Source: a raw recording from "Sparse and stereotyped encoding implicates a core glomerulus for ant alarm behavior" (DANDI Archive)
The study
The authors use two-photon calcium imaging in living clonal raider ants (Ooceraea biroi) to ask how alarm pheromones are represented across antennal lobe glomeruli, and how alike this is between individuals. Ants received alarm pheromones, general odorants or paraffin oil (negative control).

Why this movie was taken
It is one trial of the unilateral alarm pheromone series, unselected and possibly uneventful. A worker aged 97-104 days received 48% 4-methyl-3-heptanol, an alarm pheromone, from 2.3 to 7.3 s. GCaMP6s is expressed in olfactory sensory neurons (ObirOrco-QF2, 15xQUAS-GCaMP6s; the line also carries ie1-DsRed); their axons end in the glomeruli, which brighten as calcium rises. Right antennal lobe; up lateral, right anterior, though the picture may be rotated or mirrored. Left: fluorescence, dim planes brightened. Right: rise over the first two volumes, black 0% or less to white +150%; falls are not shown. 40 volumes, about 1.2 s apart, 0-47.18 s; 0.385 µm per pixel. Maximum projection of 8 of 33 planes (35-140 µm deep, 15 µm apart), so depth is lost and structures between planes may be missed. Sideways shifts were corrected plane by plane; remaining movement or depth drift can cause speckle, patches or bright edges at right.

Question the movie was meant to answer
Does calcium change in the antennal lobe around the odour, and if so where, when and for how long?

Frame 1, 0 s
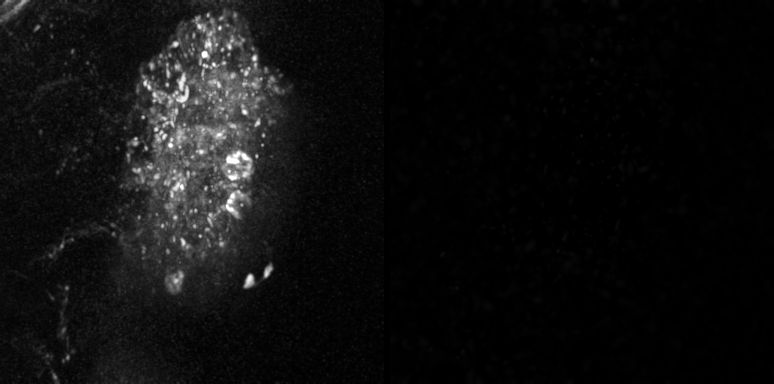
The antennal lobe is the ant's first olfactory relay, and here only its input is labelled: the axon endings of Orco-expressing sensory neurons, whose cell bodies lie in the antenna. In insects, each odorant receptor pairs with Orco to form an odour-gated cation channel. Neurons sharing a receptor generally converge on one glomerulus, of which this species has about 500, and there they excite projection neurons and local interneurons, both unlabelled here. Spikes arriving at the terminals open calcium channels, so GCaMP6s brightening reports presynaptic drive, with a decay slower than the spiking itself. The trial asks which glomeruli 4-methyl-3-heptanol recruits, whether few or many, and for how long.

The lobe is now at rest, about 2 s before odour. Resting GCaMP6s outlines a densely packed neuropil with granular, punctate terminals, and a few glomeruli stand out along the probable anterior side and near the medial end. Their brightness could mean more reporter, denser axons or higher resting calcium, so it does not show that they are responding. The rise map is almost empty, as expected because this volume forms half of its own baseline. The faint specks scattered across it are probably noise or slight movement, and no glomerulus shows a coherent rise.

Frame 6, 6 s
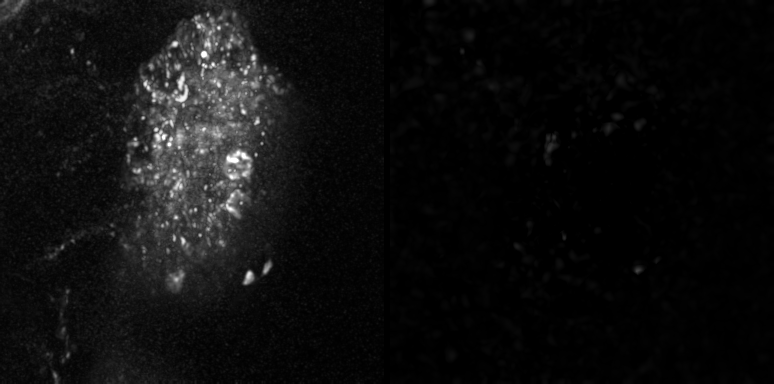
Most Orco-neuron terminals show no clear calcium rise almost 4 s into the nominal pheromone delivery, so the lobe is not broadly recruited. The resting pattern of glomeruli persists, and the rise map holds only weak, scattered patches. A small spot at the anterior margin, lateral to the brightest glomerulus, appears about 1 s after nominal onset but is already weakening by 6 s, when a posterior cluster of puncta starts to brighten. If either were real, it would mean that a few receptor types drive their glomeruli weakly.

The bright bodies at the medial-anterior end glow along their edges at about 5 s because both shift together by about 1.5 µm and then begin to slide back, so this is movement and not calcium entry. The more medial of the two bright anterior glomeruli has lost roughly a sixth of its brightness. That loss begins by about 2-4 s, with no sign yet of a pheromone response, so bleaching or depth drift is likelier than reduced sensory firing. Strongly responding glomeruli could also lie between the projected planes, so a weak map does not show that the ant's antenna missed the odour.

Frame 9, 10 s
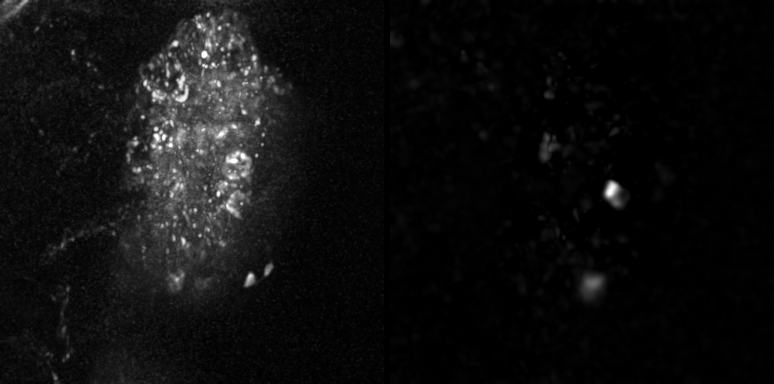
Two small groups of sensory terminals are now loading with calcium, so the lobe is answering sparsely rather than broadly. One lies near the anterior margin, between the two bright resting glomeruli, and the other, broader and weaker, near the medial end. The medial group starts to rise at 7 s, when the anterior one is barely detectable; both are clear by 8 s and grow by about a third to a half more by 10 s, and new glow appears at both sites in the fluorescence. Their compact, sustained rise beside bright neighbours that do not brighten fits glomeruli whose receptors bind the pheromone better than it fits drift.

The rise comes about 5-6 s after nominal onset, and GCaMP6s is too fast to explain that lag. The odour probably reached the antenna late: a companion study describing this laboratory's olfactometer reports a 3 s delay in redirecting the air, and takes the first five volumes as baseline because responses were not typically detected before then (PMC11265976). An off-response is less likely, since the medial rise is already under way as delivery ends. Lingering odour and slow indicator decay could both sustain the signal.

The early anterior-margin spot did not grow. The posterior cluster of puncta, weakly raised since 6 s, peaked at 8 s and is already weakening, so slight movement could still explain it.

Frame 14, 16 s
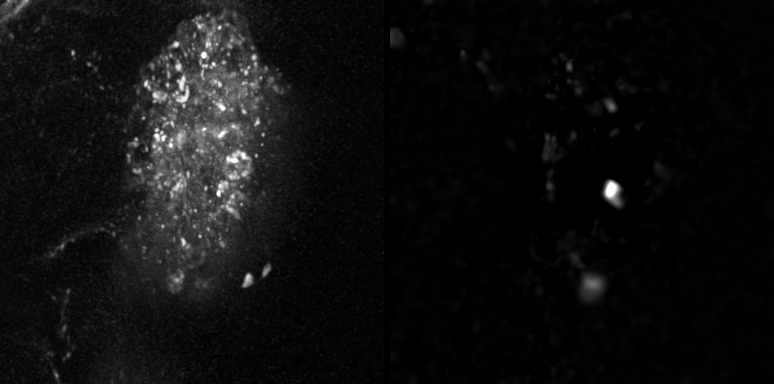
The two responding groups of sensory terminals hold their calcium almost 9 s after delivery ended, and neither shows a clear decline. The anterior group climbs until about 12 s and then stays on a plateau, with its core at the top of the map's scale, while its medial-anterior edge fades slightly. The weaker medial group peaks at about 11-12 s and has barely dropped. GCaMP6s normally decays over a second or a few, so indicator decay alone no longer explains this plateau. Calcium is probably still entering, because odour lingers near the antenna or these neurons keep firing. The lasting input would keep driving the same glomeruli, but its effect on projection neurons is not visible.

A lasting depth shift could also produce a plateau, so the absence of decay does not by itself exclude drift. Faint patches also flicker outside the lobe, which suggests slight movement. A small punctum in the lateral half brightens abruptly at about 13 s and persists; its lateness, and the small jump of the whole picture at that moment, make movement likelier than recruitment. The posterior cluster falls close to baseline at 13 s and then flickers weakly, and the patch beside the medial group also flickers, so I would not count either as a response.

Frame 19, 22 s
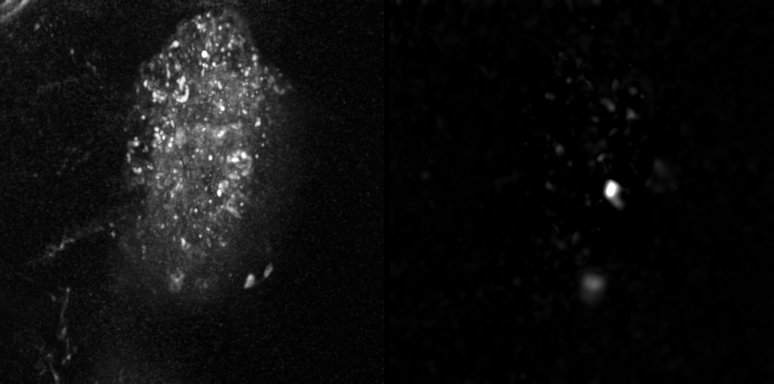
The same two groups of sensory terminals are still raised about 15 s after odour delivery ended, so their input has become a prolonged state rather than a brief pulse. The medial group, however, has begun to give up its calcium, falling since about 17 s to roughly three quarters of its peak. The anterior core stays at the top of the map's scale, which could hide a partial decline, and the group as a whole is down by about a tenth as its dimmer flank shrinks after 19 s. Lingering pheromone or persistent firing remains the likeliest cause of the long response. In flies, GABA receptors on sensory terminals sharpen responses after an odour pulse, though less at high odour intensity (PMC4994068); any such feedback here has not ended the signal.

Several lateral puncta brighten together at 17 s and then weaken, while the posterior cluster fades away and most patches outside the lobe disappear. Such scattered, opposing changes fit a small tissue shift better than late recruitment of more receptor types. Because both main groups keep their place and shape through them, I now give drift less weight there than at 16 s.

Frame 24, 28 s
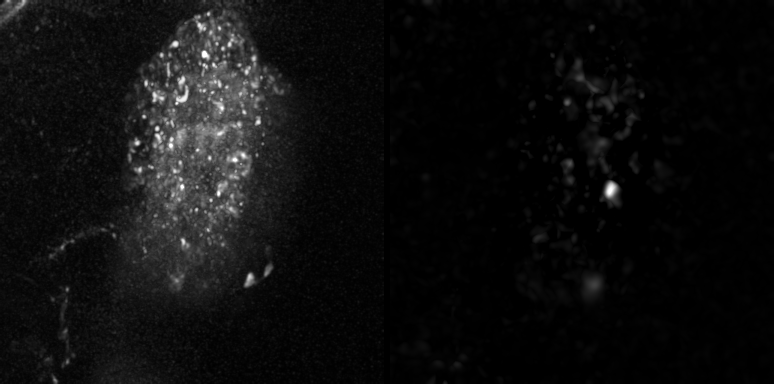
Calcium in both responding groups of sensory terminals is now falling, about 20 s after delivery ended. The medial group continues its decline and is down to about half its peak. The anterior group joins it: its flank has largely gone, its brightest core contracts, and the whole group keeps about 70% of its plateau, though the core still touches the top of the scale. So slow a decline fits odour leaving the antenna, or firing adapting, better than GCaMP6s unloading after an abrupt stop.

The tissue is also moving, so part of this fall may not be calcium. From about 24 s, weak patches spread through the lateral half of the lobe and persist. Meanwhile the bright anterior glomeruli that flank the response go on fading and blurring, the two medial-anterior bodies weaken, and several posterior puncta dim. Such mixed changes suggest a slow depth shift, perhaps with some bleaching, rather than late recruitment of many receptor types, although weak, broad activity cannot be excluded. Drift therefore deserves more weight than I gave it at 22 s, especially for the timing of the decline.

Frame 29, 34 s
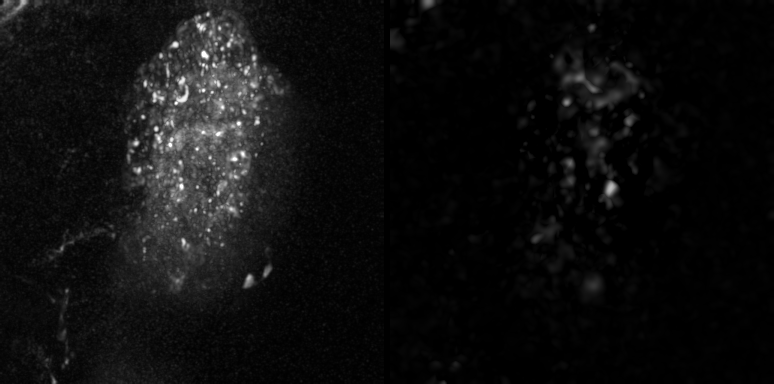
Calcium in the anterior group of sensory terminals continues to fall and is about half its plateau, about 27 s after delivery ended. Its core pauses briefly at 29-30 s and then dims to 34 s without moving, while the medial group weakens more slowly, to roughly 40% of its peak. Since the core has come off the top of the map's scale, clipping no longer hides its decline. Gradual odour clearance, or adaptation of receptors and firing, would let pumps and exchangers remove calcium faster than it enters, but the movie cannot separate these causes.

Elsewhere, weak rises strengthen, most clearly from 31 s, as curved bands and patches in the lateral half. Their rim-like shapes, and a simultaneous rise at the structure beyond the lobe's lateral-posterior side, point to tissue movement rather than late recruitment of many glomeruli. That movement could also carry the responding terminals out of the sampled planes, so the decline is likely real but its rate is uncertain.

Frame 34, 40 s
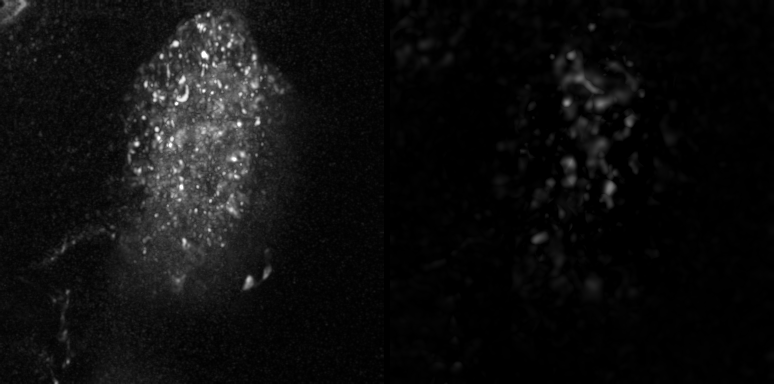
Calcium in the anterior group of sensory terminals keeps falling, about 33 s after delivery ended, yet it has not returned to baseline. Its core changes little until about 36 s, then dims in place to a mid-level rise by 40 s, while the medial group remains as a faint patch. This slow tail fits weak remaining drive from lingering odour or continued firing, with calcium removal now ahead of entry.

A pair of spots posterior to the anterior group strengthens until about 38 s, and a compact spot at the medial-posterior edge sharpens from 35 s and stays. Late recruitment of other receptor types is possible, but movement is likelier. The transverse band of fluorescence across the lobe fades after 38 s, the structure beyond the lateral-posterior side changes outline, and new weak patches appear outside the lobe. That shift may also contribute to the anterior dimming, so the true decay time stays uncertain.

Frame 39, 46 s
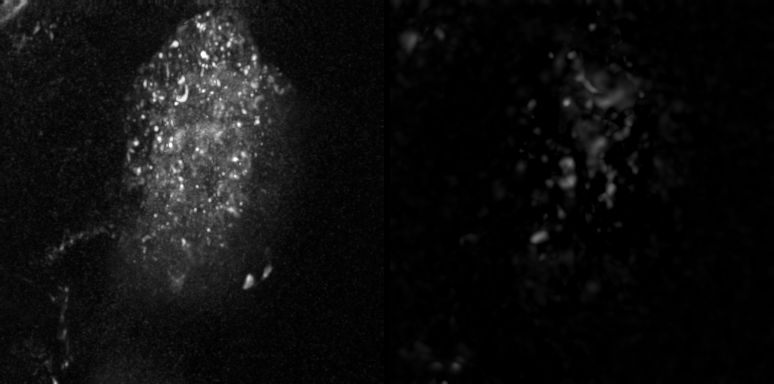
The anterior group of sensory terminals has lost most of its calcium signal, almost 39 s after delivery ended, but is not quite back to baseline. Its core dims unevenly, with a brief partial recovery at 45 s, and leaves a weak, elongated remnant, while the medial group almost vanishes. Calcium removal therefore probably still outpaces entry as odour clears or firing adapts.

The spots posterior to the anterior group strengthen again at 44-45 s. Together with the medial-posterior spot and the lateral bands, they now rival or exceed the anterior remnant. Late, lasting recruitment is possible, but patches also sharpen outside the lobe at its lateral-posterior and medial-posterior sides, so slow tissue movement is likelier.

Overall, the trial best supports a sparse response in two groups of terminals, clear from about 8 s. The medial one declines from about 17 s and the anterior one from about 20-22 s, reaching half their peaks near 28-29 s and 34 s. Drift leaves the end, and the identity of the glomeruli, uncertain.

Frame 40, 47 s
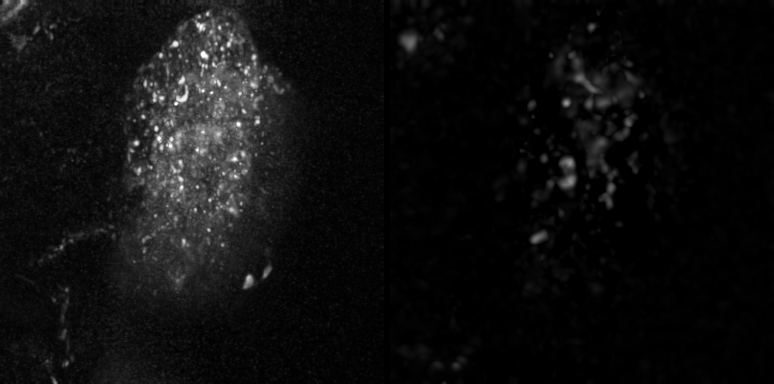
The lobe changes little over this last volume, almost 40 s after delivery ended. The anterior group's weak, elongated remnant keeps its shape and dims slightly at most, so its sensory terminals may still hold some calcium above baseline. One volume cannot show whether that tail has stalled or is still falling. The medial group remains near baseline.

The broad lateral patch breaks up and weakens, while the paired spots posterior to the anterior group and a small round lateral spot brighten slightly. Opposite changes within about a second, alongside brightening of the structure beyond the lateral-posterior side, look more like slight tissue movement than new sensory drive. These steps are also close to ordinary flicker, so none counts as an event. The recording therefore ends before clean recovery: it supports sparse, prolonged presynaptic activation, but cannot say when the pheromone's drive on these terminals stopped.

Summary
Orco-expressing sensory neurons carry odour information from the antenna to glomeruli, where spikes open calcium channels in their terminals and GCaMP6s reports the calcium that enters. At rest (0 s) the terminals form a dense, punctate neuropil with a few bright glomeruli. During nominal delivery (2.3-7.3 s) most stayed near baseline. The medial group began to rise at 7 s, and by 8 s two compact groups had clearly loaded with calcium, a strong one near the anterior margin between two bright resting glomeruli and a weaker one near the medial end. Most of the lobe did not join them, as expected from earlier work in which alarm pheromones excite only a few of about 500 glomeruli (PMC11265976). The anterior group held a plateau from about 12 s to 20 s, fell to half by about 34 s and left a weak remnant at 46-47 s. The medial group peaked at about 12 s, declined from about 17 s, was at half by 28-29 s and nearly vanished. This is longer than indicator decay explains, so odour probably lingered or firing continued. Scattered rises spread from about 24 s, mostly through slow movement or depth drift, which makes the exact recovery hard to time.

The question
Yes for where and when it starts, less surely for when it ends. Calcium rises in two small groups of sensory terminals, one anterior and one near the medial end, clear at 8 s and compact at 10 s, when neighbouring glomeruli keep their outlines though somewhat dimmer than at 0 s. A second 4-methyl-3-heptanol trial in the same ant raises both sites again with the same timing, and 4-methyl-3-hexanol also raises both together with further sites; drift would not repeat this. At 28 s the anterior core remains strong and the medial group is at half; by 47 s little remains of either. The late lateral and posterior rises at 40 and 47 s are not convincing responses, because in the same ant's other trials rises at these places are weak or come and go with movement. Without this ant's paraffin trial, and with 15 µm gaps between planes, odour specificity is not proved and glomeruli may have been missed.

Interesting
1. The clear response begins about 5-6 s after nominal odour onset. Late odour arrival is likeliest: a companion study describing the olfactometer reports a 3 s delay and baselines its first five volumes because responses were not typically seen before then (PMC11265976). An off-response is unlikely, since the medial group rises as delivery ends and, with hexanol in the same ant, the anterior group rises by 6 s. A photoionization detector at the antenna and varied pulse lengths would settle it.

2. Calcium stays above half its peak for some 20-27 s after delivery. It lasts similarly or longer in the repeat trial but is shorter with hexanol, where the same anterior site falls to half by about 27 s and the medial one by 18 s. The odour therefore affects the tail, which indicator decay alone would not explain. Pheromone sticking to tubing or antenna is a candidate; in moths, apparent sustained pheromone responses were largely traced to odour adsorbed in the delivery tube (PMC11449909). Persistent firing, which could prolong the alarm signal, remains possible. Clean-air flushing, lower doses and antennal recordings would test it.

3. The two bright anterior glomeruli flanking the response fade through the trial, starting by about 2-5 s, before any response is visible. Similar fading recurs in the same ant's other trials, so inhibition triggered by the responding glomeruli is a poor explanation for its start; drift or reversible bleaching is likelier, and a fall in resting calcium is not excluded. Denser depth sampling with a calcium-insensitive reference in the same terminals, then GABA-receptor blockers, would test it.

